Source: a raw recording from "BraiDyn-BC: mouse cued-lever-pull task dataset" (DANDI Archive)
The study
25 water-restricted, head-fixed mice learned over 15 sessions to pull a lever with the right forelimb after a tone for water, while activity across the dorsal cortex was imaged. The collection was made to relate cortex-wide activity to movement and to behavioural change during learning; the mice were also imaged at rest.

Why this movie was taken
It is one resting-state recording, made after the training day 7 task with the mouse awake and satiated; no tones or rewards, lever free to pull. Female VGluT1-Cre::Ai162 mouse, 201 days old, GCaMP6s in excitatory neurons, imaged through the intact skull (population signal, not single cells). Olfactory bulbs top, visual cortex bottom, left hemisphere left. Left panel: blue-excited fluorescence, fixed contrast. Right panel: blue minus violet dF/F against each pixel's 25th percentile in the clip, -7.8% (black) to +34.9% (white); some blood-flow signal remains on vessels. Clip 0-59.4 s, 199 frames, each averaging 9 raw frames (about 0.3 s), so faster events are blurred. Scale not recorded. Lever pulls: 22.4, 35.8, 41.4, 46.3-46.6, 51.6-52.3, then repeatedly from 53.9 to 58.9 s. Lick contacts: 21.4, 35.1-35.5, 41.2-41.8, 45.9-46.6, 51.4-51.8 s. Load-sensor body movement is highest from 52 s. The excerpt was not chosen for its content.

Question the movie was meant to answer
How does activity across the dorsal cortex vary in an awake mouse without task cues, and does it relate to spontaneous movements, lever pulls or licks?

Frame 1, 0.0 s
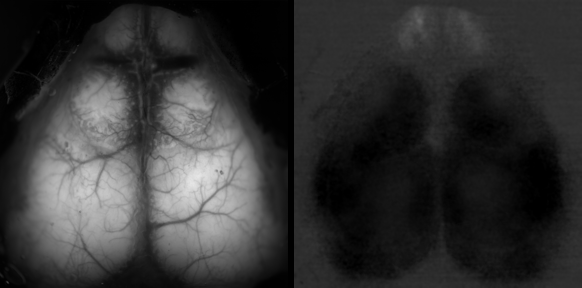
The dorsal cortex of an awake mouse is seen here through the intact skull: olfactory bulbs in front, then frontal motor cortex, somatosensory cortex behind and to the side, retrosplenial cortex along the midline and visual cortex at the back. Excitatory neurons carry GCaMP6s, which brightens when spiking and synaptic input let calcium in. Each spot pools many cell bodies, dendrites and axons, so the signal reports local population activity, with a decay of around a second that outlasts the spikes. Surface vessels and the midline sinus absorb light and appear dark in the raw fluorescence. In other work, thalamic input, long-range and callosal connections and arousal-linked neuromodulators coordinate these areas, and spontaneous movement recruits much of the cortex. With no cues or rewards, the recording asks whether internally generated activity follows lever pulls, licks or body movement.

The cortex begins in a low state: both hemispheres sit below their own 25th-percentile level, most deeply in lateral somatosensory and frontal-motor areas, and nearly symmetrically. No lever pull or lick is recorded here, consistent with quiet rest. The olfactory bulbs are instead above baseline, perhaps from breathing-driven or odour input, so they need not follow the cortex.

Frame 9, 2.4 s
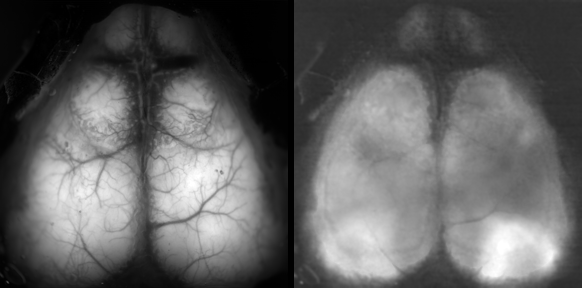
The cortex produces two spontaneous activations within about two seconds, with no recorded lever pull or lick, so what the first note called a low state looks more like a trough in ongoing fluctuations. GCaMP6s signal first rises together in frontal, motor and somatosensory cortex of both hemispheres by 0.9 s, while visual cortex stays low. It then shrinks to matching anterolateral frontal bands by 1.5 s. That drop is fast for GCaMP6s, but raw fluorescence falls just as far, so the blood-flow correction did not create it.

The second activation, under way by 2.1 s, reaches almost the whole cortex and becomes strongest in visual cortex, slightly more on the right. Shared arousal or thalamic drive, with callosal coupling, probably sets the symmetry. The visual peak could reflect internally generated activity, eye movement or a change in visual input; the frames cannot separate these. The olfactory bulbs dim before the first activation but are already raised at 1.8 s, one frame ahead of the second, so their relation to cortex is not fixed.

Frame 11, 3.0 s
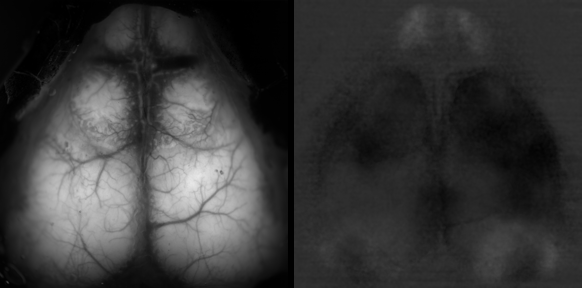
The cortex falls out of its second activation almost as a whole, returning within about 0.6 s to a low state like the one at the start. Frontal, motor and somatosensory cortex drop below their own 25th percentile, deepest in the right lateral somatosensory region and in a small left sensorimotor patch that was already the weakest part of the activation. Midline retrosplenial cortex also dips. Visual cortex, which peaked highest, stays elevated longest, especially on the right, where the last signal surrounds a dimmer centre, perhaps because primary and higher visual areas decay differently.

Such a shared shutdown suggests that common excitatory drive is withdrawn, probably thalamic or arousal-linked. The raw fluorescence also dims, so violet subtraction alone did not create the fall, though its speed is still hard to explain by GCaMP6s decay alone; light absorbed by rising blood volume could add to it. The olfactory bulbs are brightest at 2.7 s and remain above baseline, again separating from cortex. No lever pull or lick accompanies this cycle.

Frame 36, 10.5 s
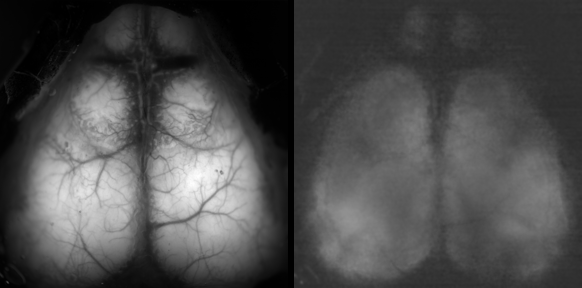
The cortex fires a rhythmic series of brief, bilateral activations, at 4.5, 6.0, 8.4 and 10.2 s. With the two before, that makes six in about 10 s, each roughly 0.6 s wide and followed by a trough below baseline. The leading areas change: at 4.5 s frontal, motor and especially lateral somatosensory cortex, around the expected whisker area, with paired retrosplenial patches and visual cortex low; at 6.0 s nearly the whole cortex; at 8.4 s frontal cortex, just after lateral somatosensory cortex was lowest and a small right posterolateral visual focus appeared. At 9.9 s visual cortex activates almost alone, much more on the left, one frame before the rest joins; the posterolateral signal at 10.5 s is this event fading.

No lick or pull occurs and body movement is low, so a recurring internal rhythm is more likely than actions. It could be slow synchrony of quiet or drowsy rest, as known from other work (PMC4686423), or abnormal synchrony: some GCaMP6 mouse lines show brief, large, bilateral cortical events (PMC5604087). Area-specific input must still shape each one. The olfactory bulbs peak at 6.9 s as cortex falls, so they do not follow the rhythm.

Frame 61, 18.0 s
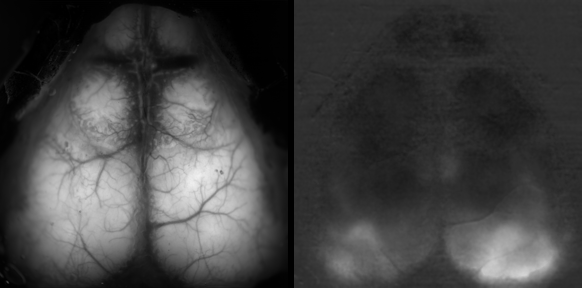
Visual cortex now activates largely on its own, once the rhythmic whole-cortex activations have died away. The activation seen at 10.5 s has collapsed by 11.1 s; three more follow at 11.4, 13.2 and 14.7 s, each about half a second wide. The one at 11.4 s is the strongest so far in frontal and somatosensory cortex, over 20%, the next two are progressively weaker, and the last two largely spare visual cortex. By 15.6 s the whole cortex is low, visual cortex lowest; faint frontal and lateral somatosensory patches follow until 16.8 s.

Visual cortex then rises from this trough on both sides, and by 18.0 s its right side is about twice as strong as its left, while frontal, motor and somatosensory cortex stay low. Only a small midline retrosplenial focus accompanies it. This slower, local rise favours area-specific drive, probably from visual thalamus and local recurrent circuits. Eye movement or changed visual input remain possible. The right bias reverses the left bias at 9.9 s, so neither hemisphere is a fixed leader. The right front edge follows a large vessel, so it need not be an area border.

The olfactory bulbs peak at 13.8 s between two cortical events and are below baseline by 15.3 s, again independently of cortex. No lever pull or lick occurs.

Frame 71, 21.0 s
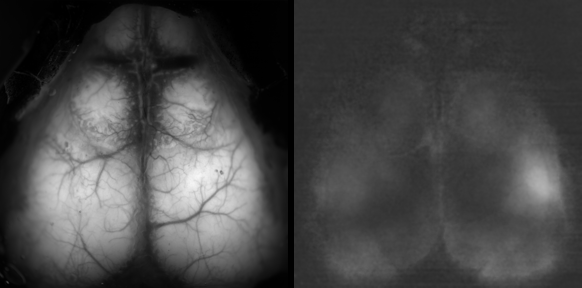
Activity passes from visual cortex to a mainly one-sided focus in right lateral somatosensory cortex, probably the whisker area, though neighbouring secondary somatosensory or auditory cortex is possible. Right visual cortex peaks at 18.6 s and then fades over about 2 s, a pace that GCaMP6s decay can explain, unlike the earlier abrupt collapses. The lateral focus is clear by 19.5 s and strengthens through 21.0 s. The tissue between stays dimmer, which argues against a simple wave spreading forward and favours separate drive.

The matching left region is still in a trough at 18.9 s and recovers only weakly, so callosal coupling does not enforce symmetry. Left whisker or face input would fit, but was not measured. The focus precedes the lick at 21.4 s by nearly 2 s, so movement preparation is possible but unproven; a right-forelimb pull would be expected to engage left motor cortex, yet frontal cortex rises only faintly on both sides. The olfactory bulbs go from deeply low to briefly raised at 20.4 s.

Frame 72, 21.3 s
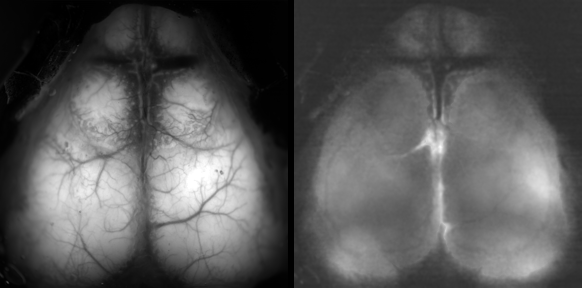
The whole dorsal cortex rises within one frame, about 0.3 s, around the lick at 21.4 s and about a second before the lever pull at 22.4 s. Frontal, motor and somatosensory cortex lift on both sides and the olfactory bulbs rise with them, while right lateral somatosensory cortex stays strongest and visual cortex stands out posteriorly. Shared movement- or arousal-related drive is plausible, and GCaMP6s can rise this fast, but frame averaging hides whether the rise precedes the lick.

Part of the signal is not neuronal. The strongest change follows the midline sinus and the veins branching from it, where raw fluorescence rises by about 40%, as expected if less blood absorbs light there; venous pressure, blood volume or slight brain movement could cause this. Away from the vessels, tissue rises in raw fluorescence at least as much as in the corrected signal, so the correction did not create the diffuse rise and much of it is probably neuronal. No clear left forelimb motor focus emerges.

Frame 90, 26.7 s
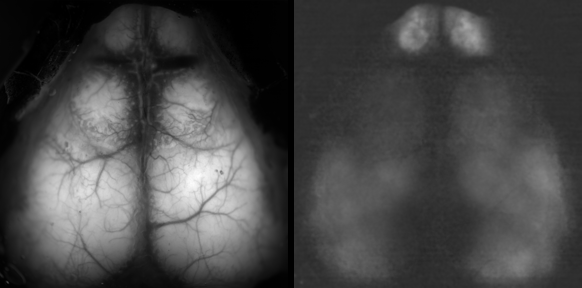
The cortex reaches a strong bilateral activation around the 22.4 s lever pull, then shuts down region by region. At 22.2 s somatosensory and visual cortex are high on both sides, the right somatosensory region most, and raw fluorescence there is bright too. The midline vessel flare has mostly gone, so the sustained signal is probably largely neuronal. By 23.1 s frontal cortex has faded and lateral cortex is fading, leaving paired medial foci, probably limb or trunk somatosensory cortex or adjoining parietal cortex. Their symmetry fits postural or whole-body feedback better than a right-forelimb command alone.

Visual cortex holds until about 24.0 s, then declines over roughly a second, a slower fall than the earlier brief events and closer to what GCaMP6s decay allows. By 25.2 s lateral and visual cortex are below baseline, with faint medial foci remaining. Activity then resumes without recorded pulls or licks: anterolateral frontal bands and visual cortex at 25.8 s, then weaker lateral somatosensory and visual activity at 26.7 s. The olfactory bulbs peak at 23.4 s while frontal cortex is already low, share the trough, and are bright again by 26.4 s with cortex only modestly active, so their coupling remains inconsistent.

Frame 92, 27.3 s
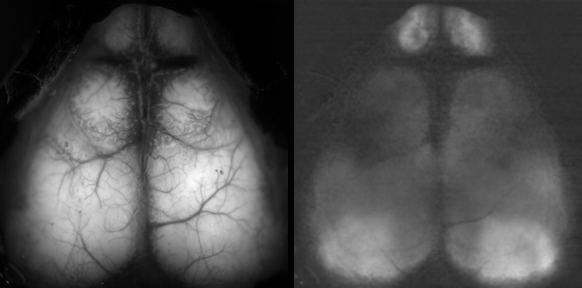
Visual cortex activates strongly and almost symmetrically, on top of a weaker rise across frontal, somatosensory and retrosplenial cortex, with no recorded lever pull or lick. It climbs from a faint posterior rise to beyond the display ceiling by 27.0 s, then loses much of that signal by 27.3 s while remaining the most active cortical area. Common visual thalamic drive to both hemispheres is plausible, triggered perhaps by an eye movement or a change in light, or generated internally.

GCaMP6s can rise this fast but should not fall so far in 0.3 s, so the peak's amplitude is uncertain. Faint outlines beyond the brain at 27.0 s suggest brief movement. Still, the olfactory bulbs barely change and the visual regions stay raised, which argues against a uniform lighting error. The left front edge lacks a comparable large vessel, so the vascular explanation I offered for the right edge at 18.0 s now looks less likely than an areal border.

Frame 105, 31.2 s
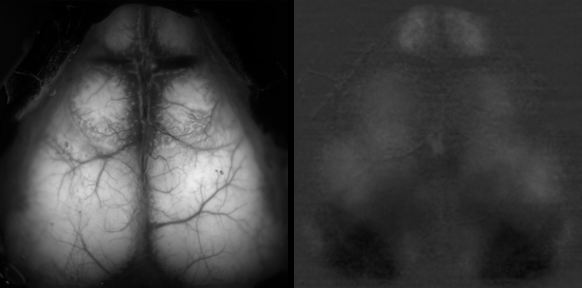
Visual cortex swings from the most active area to the least active, while the rest of the cortex passes through another trough and a weaker activation, with no recorded pull or lick. By 27.9 s somatosensory and medial motor cortex have collapsed on both sides, leaving matching anterolateral frontal bands. These bands also appeared at 1.5 and 25.8 s, so they are probably a recurring frontal network, perhaps orofacial motor cortex, which can be active without licking.

By 28.5 s visual cortex is itself low. When frontal, somatosensory and midline retrosplenial cortex rise at 30.0 s, strongest posterolaterally, visual cortex lags behind, and it is deeply low again at 31.2 s. Reduced thalamic drive or recurrent inhibition after the strong activation would explain this; so would delayed blood inflow to the same tissue, if imperfectly corrected.

The olfactory bulbs fall below baseline as cortex rises at 30.0 s and recover by 31.2 s, an opposition that earlier cycles did not keep.

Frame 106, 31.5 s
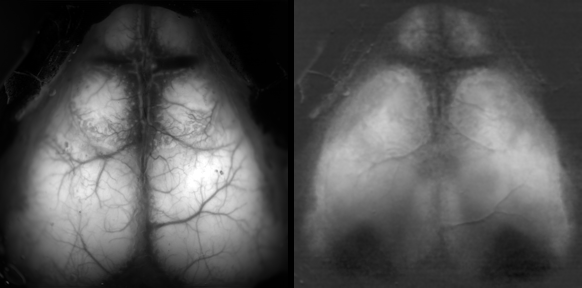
Frontal, motor and somatosensory cortex activate together in both hemispheres within one frame, about 0.3 s, while posterior visual cortex stays in its trough. Signal is strongest in the lateral frontal-motor and somatosensory regions, and paired retrosplenial strips rise less. A shared thalamic or arousal-linked input, or the same cortex-wide synchrony as in the early rhythmic series, could drive the onset, but the sparing of visual cortex, the reverse of 18.0 s, shows that its reach is area-specific. The visual trough could reflect continuing low thalamic drive or recurrent inhibition, though uncorrected blood inflow remains possible.

The rise is probably largely neuronal: raw fluorescence climbs as much as the corrected signal, by about 15% in frontal and somatosensory cortex, and tissue between the vessels brightens while the midline sinus and large veins stay dimmer, opposite to 21.3 s. Stronger outlines beyond the brain suggest slight movement, but body movement is low. Whisking or a small postural shift could still be the trigger, since no lick or pull follows for over 3 s. The olfactory bulbs rise only a little from an already raised level, so they barely share this onset.

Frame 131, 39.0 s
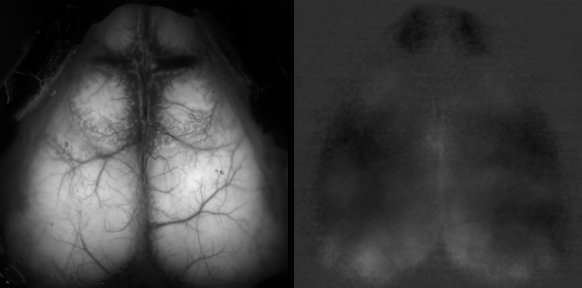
The cortex repeats much of its earlier response around a lick and lever pull, suggesting a movement-linked sequence rather than another arbitrary fluctuation. Before it, paired anterolateral frontal bands activate on their own from 32.4 to 33.0 s, at 20-23% stronger than in the shared onset at 31.5 s, while posterior cortex is deeply low. They drop by 33.6 s, return more weakly near 34.2 s, and then fade. They do not stand out during licking at 35.4 s, which weakens my orofacial-motor interpretation of them.

From 35.1 s, as licking starts, both hemispheres rise, with lateral somatosensory, paired medial and visual foci. The midline sinus flares as it did at 21.3 s, so blood-volume or brain-movement effects probably recur with this behaviour. After the 35.8 s pull, the sinus signal largely fades and frontal cortex is low, but visual cortex peaks near 36.5 s and the medial foci persist to 37.8 s, stronger on the right. This later activity is probably largely neuronal, perhaps postural feedback plus arousal or visual input.

By 39.0 s lateral somatosensory cortex is in a trough, with only weak visual activity left. The olfactory bulbs, brightest near 36.2 s, are low too.

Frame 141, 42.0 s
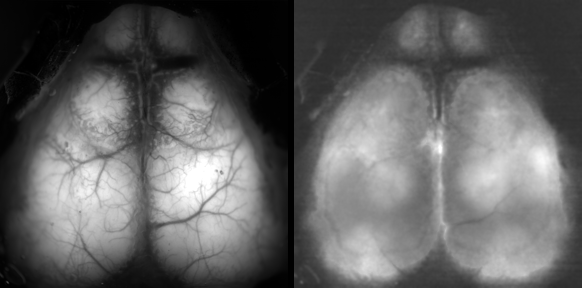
The cortex runs its lick-and-pull sequence a third time, beginning with the right lateral somatosensory focus seen before the 21.4 s lick. Visual cortex strengthens first, modestly and more on the left, by 39.6 s. By 40.5 s the lateral focus is clear, with a weaker left counterpart and faint paired medial frontal signal, about 0.7 s before licking at 41.2 s. Whisking or facial movement leading into the action could drive it; motor preparation is possible, but neither was measured.

At 40.8 s both hemispheres rise together, lateral somatosensory and medial frontal cortex most, at least a frame before the first recorded lick contact. The activation can therefore precede licking, which fits preparation, arousal or an unrecorded facial movement. The olfactory bulbs and the midline sinus follow at 41.1 s; the sinus peaks at 41.4 s and starts to weaken by 42.0 s as licking ends, so it probably reflects blood-volume or brain-movement effects. Somatosensory, paired medial and visual regions meanwhile keep brightening, in raw fluorescence as well, supporting a neuronal contribution. Their bilateral, right-biased pattern still favours whole-body or facial feedback over right-forelimb command alone.

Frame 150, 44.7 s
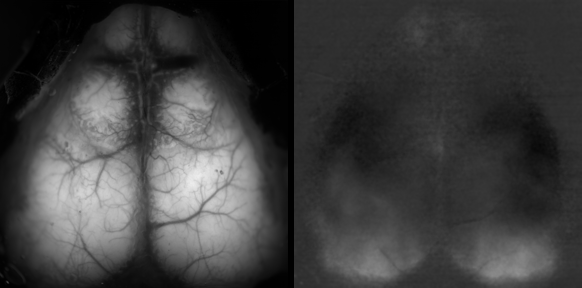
The cortex shuts down after the 41.4 s pull in the same regional order as after the first two pulls, which strengthens the case for a repeatable movement-linked sequence. Medial frontal cortex fades first, and the midline sinus flare is nearly gone by 42.9 s. The paired medial foci, probably limb or trunk somatosensory cortex, hold until 43.2 s, stronger on the right, then largely disappear by 43.8 s. Raw fluorescence there dims sooner, to about half the corrected signal on the left by 43.2 s, so the foci fit neuronal activity, perhaps postural feedback that ends as the body settles, but their late strength depends on the blood-flow correction.

Visual cortex peaks on the right at 42.3 s and holds on the left until 43.2 s, then declines gradually, at a pace GCaMP6s decay can explain. Its left side is at least as strong as its right, so the earlier right bias is not fixed. A left posterolateral patch lingers at 44.4 s, while lateral frontal and adjoining somatosensory cortex sink into a trough, from withdrawn drive or delayed blood inflow. The olfactory bulbs peak near 43.3 s, after frontal cortex has dimmed, perhaps with sniffing.

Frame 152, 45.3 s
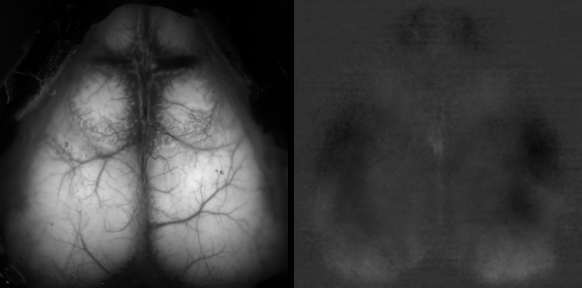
The sensorimotor cortex sinks to a trough on both sides and starts to climb out of it within 0.6 s, just before the next licks and pull. By 45.0 s the low signal spreads from lateral somatosensory into neighbouring frontal-motor cortex, while retrosplenial and visual cortex stay higher. By 45.3 s frontal and medial cortex are back near baseline, leaving only lateral somatosensory cortex deeply low, more on the right. Returning thalamic or arousal-linked drive could explain this, but so fast a dip may also include imperfect blood-flow or motion correction. Visual cortex meanwhile keeps fading.

Right lateral somatosensory cortex is therefore suppressed about 0.6 s before the 45.9 s lick, when at 40.5 s it was already active. This weakens its earlier focus as a fixed precursor or preparatory signal; variable whisker or facial input is more likely.

The olfactory bulbs switch from raised to low, perhaps as sniffing changes. The small midline spot persists without a sinus-wide flare, so its source remains uncertain.

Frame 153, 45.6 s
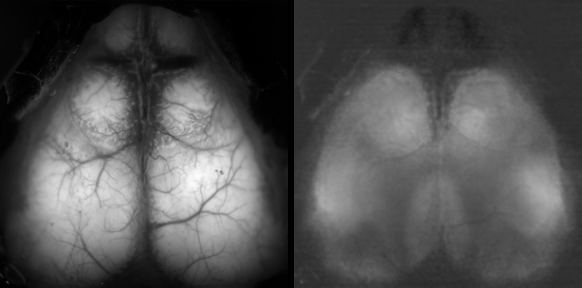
Frontal-motor and lateral somatosensory cortex switch from trough to strong activity on both sides within one frame, just before or at the first lick at 45.9 s and ahead of the 46.3 s pull. Paired retrosplenial strips rise less, visual cortex only weakly. The medial territory behind the motor areas also lags, although it held the late foci after earlier pulls; this fits motor and facial drive leading limb or postural feedback, but is not proof. Both frontal areas engage, so preparation of a right-forelimb pull alone is an insufficient explanation.

The midline sinus has only begun to brighten while tissue is already strong, the same order as at 40.8 s, and raw fluorescence rises with the corrected signal, so much of the rise is probably neuronal. Faint outlines beyond the brain suggest slight movement, which could add to it. The pattern resembles 31.5 s, when no lick followed for over 3 s, so it is not specific to licking. My 45.3 s doubt was too strong: lateral cortex does activate around this lick, though later and bilaterally. The olfactory bulbs stay low.

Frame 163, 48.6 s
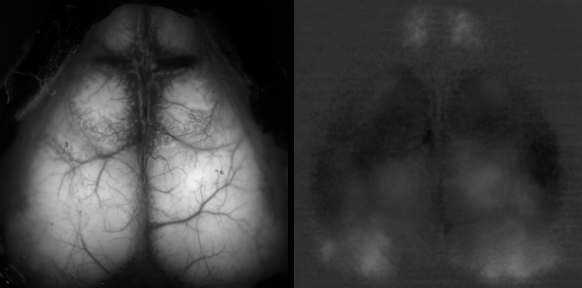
The cortex completes its lick-and-pull sequence for a fourth time, with frontal and lateral activity leading, peaking at 45.9 s, the paired medial foci next and visual cortex last. These foci, probably limb or trunk somatosensory cortex, emerge by 46.5 s, during the pull, and stand out at 47.1 s after it ends, larger on the right, while medial frontal cortex has already dropped. This order supports postural or limb feedback following motor and facial drive. Visual cortex is strongest near 47.7 s, especially on the left, then fades with the foci; by 48.6 s frontal and lateral somatosensory cortex are in a trough.

The midline sinus flares strongly from 45.9 to 46.5 s, after the tissue onset at 45.6 s. Its tie to licking and pulling suggests venous pressure or brain movement rather than slower activity-driven blood flow. Frontal and lateral tissue is already past its peak while the sinus is brightest, so the flare did not generate the main cortical rise, though it may inflate the diffuse signal. The olfactory bulbs again brighten late, peaking near 47.5 s, perhaps with sniffing.

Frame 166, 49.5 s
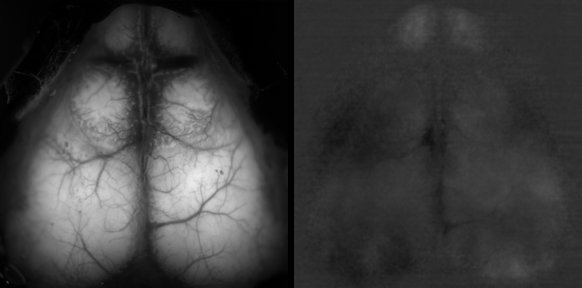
The cortex produces another brief, near-global activation, with no recorded lick or pull. By 48.9 s, within one frame, frontal, motor and somatosensory cortex rise on both sides, more on the right. The right lateral somatosensory region swings from deep trough to strongest signal, probably through whisker or facial input on top of shared arousal or thalamic drive. Medial posterior cortex and much of visual cortex rise less. The onset resembles those at 31.5 and 45.6 s, so it recurs with or without licking.

The midline sinus stays dim, which supports tying its flare to licking and pulling, and raw fluorescence rises with the corrected signal. Outlines beyond the brain hint at slight movement, but the load sensor reads low at this time, so an unmeasured facial movement or internally generated synchrony is more likely than a body twitch.

By 49.5 s the activation has collapsed, too fast for GCaMP6s decay alone, leaving left lateral cortex and parts of visual cortex low and only faint right lateral and posterior visual signal. The olfactory bulbs stay slightly raised throughout, again apart from cortex.

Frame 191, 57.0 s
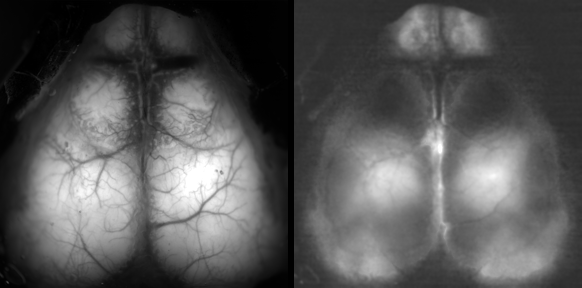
The cortex leaves its brief cycles for a sustained movement-associated state. From a near-global trough at about 50.1-50.4 s, deepest in lateral somatosensory cortex, frontal, lateral somatosensory, medial and visual areas are active by 51.9 s, during the fifth pull. By 53.4 s frontal-motor cortex has fallen back close to baseline, while the paired medial foci climb to over 30% near 55.5 s and stay high through 57.0 s.

These foci now last over 5 s, matching high body movement rather than one pull. This strengthens their identity as limb or trunk somatosensory cortex, probably kept active by continuing body feedback. Low frontal signal despite repeated pulling suggests general body motion, though delayed blood inflow could mask motor activity. Visual cortex and the olfactory bulbs also stay raised, perhaps through arousal and sniffing.

The sinus flare weakens to about a third at 54.6 s while the foci persist, and raw fluorescence in the left focus is raised by about 25%, supporting a neuronal origin with some added blood-flow correction. The flare is present at 53.1-53.4 s without a recorded lick or pull, so I was wrong to confine it to those actions; body movement is a better correlate.

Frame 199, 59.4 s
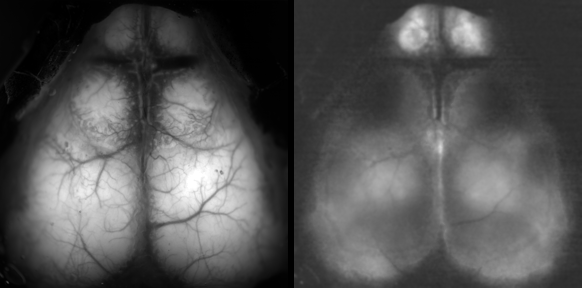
The paired medial foci, probably limb or trunk somatosensory cortex, relax but do not switch off as the last pulls end at 58.9 s. Both dim from about 28% at 57.0 s to about 20% by 58 s, at a pace GCaMP6s decay can explain, then level off, and the right focus loses its brightest core. Because the fade begins while pulling continues, it suggests easing body feedback or sensory adaptation rather than a response to each pull. The midline sinus signal fades alongside until 58.8 s, so a shared blood-flow or movement component remains possible, but it rebounds at 59.1 s around the last pull while the foci stay level, which partly separates the two.

Primary visual cortex also declines slightly. By 59.4 s, signal rises slightly in posterolateral cortex and in medial frontal strips, while lateral frontal-motor cortex remains low. This may be the start of another activation, but the clip ends. The olfactory bulbs brighten from 58.5 s as cortex weakens and reach their highest level of the clip, perhaps with sniffing.

Overall, cortex cycles without recorded actions, but movement repeatedly favours medial somatosensory and visual activity.

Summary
Excitatory neurons across the dorsal cortex are coupled by callosal and long-range connections and, in other work, by thalamic input and arousal. Their pooled GCaMP6s signal began in a rhythmic state: nine brief, bilateral activations in the first 15 s, on average 1.7 s apart and roughly half a second wide, separated by shared troughs. Leading areas changed, from frontal and somatosensory (4.5, 8.4 s) to visual (2.4, 9.9-10.2 s). The series then stopped; single events of this kind returned at 27.0, 31.5 and 48.9 s. Slower, local states also occurred: visual cortex nearly alone at 18.0 s, right lateral somatosensory cortex at 21.0 s, anterolateral frontal bands at 32.7 s.

Around the first four lick-and-pull bouts, activation lasted longer, about 2-3 s, and gave way to paired medial foci, probably limb or trunk somatosensory cortex, and late visual activity. Frontal cortex faded early, as at 23.1, 43.2 and 47.1 s. During strong body movement from 52 s, the foci stayed active for over 5 s with lateral frontal cortex low, and remained raised at 59.4 s. Brief events fell faster than GCaMP6s decay readily explains, but in raw fluorescence too, so the blood-flow correction did not create them. Midline sinus flares accompanied movement, so amplitudes then include some blood-flow or motion signal.

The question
The movie answers this partly. Activity clearly varies without cues or recorded actions: the brief events at 2.4, 6.0, 11.4, 27.0 and 31.5 s, with different leading areas, occurred without licks or pulls. It is also related to movement: four bouts (about 21-24, 35-38, 41-44 and 45-48 s) share a similar sequence, and high body movement accompanies sustained medial activity at 53.4-57.0 s. Licks and pulls occur too close together to separate, and few bouts were recorded. Cortex-wide activation preceded the recorded lick contact at 40.8 and 45.6 s, but lateral somatosensory cortex was suppressed at 45.3 s and similar onsets at 31.5 and 48.9 s led to no lick, so no reliable precursor emerged. No left-forelimb motor focus stood out; bilateral patterns favour body feedback or arousal, but cause and direction remain unproven.

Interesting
1. Visual and sensorimotor cortex can take opposite states (9.9, 18.0, 31.5 s), and the stronger visual side switches (left at 9.9 s, right at 18.0 s). Separate thalamic drive or changing visual input could explain this. The dissociation is fairly certain, its cause is not. Pupil and eye tracking, recordings in darkness and visual-thalamus silencing would test it.

2. The brief cortex-wide events rise in one or two frames and largely collapse within about 0.6 s, mostly while body movement was low. Comparable clips from two other resting mice of this line showed none this brief and large. They could be slow synchrony of quiet or drowsy rest (PMC4686423), or abnormal synchrony like the brief, bilateral, mostly anterolateral events reported in some GCaMP6 lines (PMC5604087), a survey that lists no mice of this genotype. The events are certain, their nature is not. Unaveraged frames, local field potentials, and pupil and face video would separate these.

3. The olfactory bulbs do not consistently follow the cortex: low at 18.6 and 45.3 s, peaking at 13.8 s between cortical events, brightest at 59.4 s as the medial foci weaken, and often peaking late after pulls. Sniffing may drive them. I am confident of the variable coupling but unsure of the cause. Nasal airflow recording and brief naris block would test it.

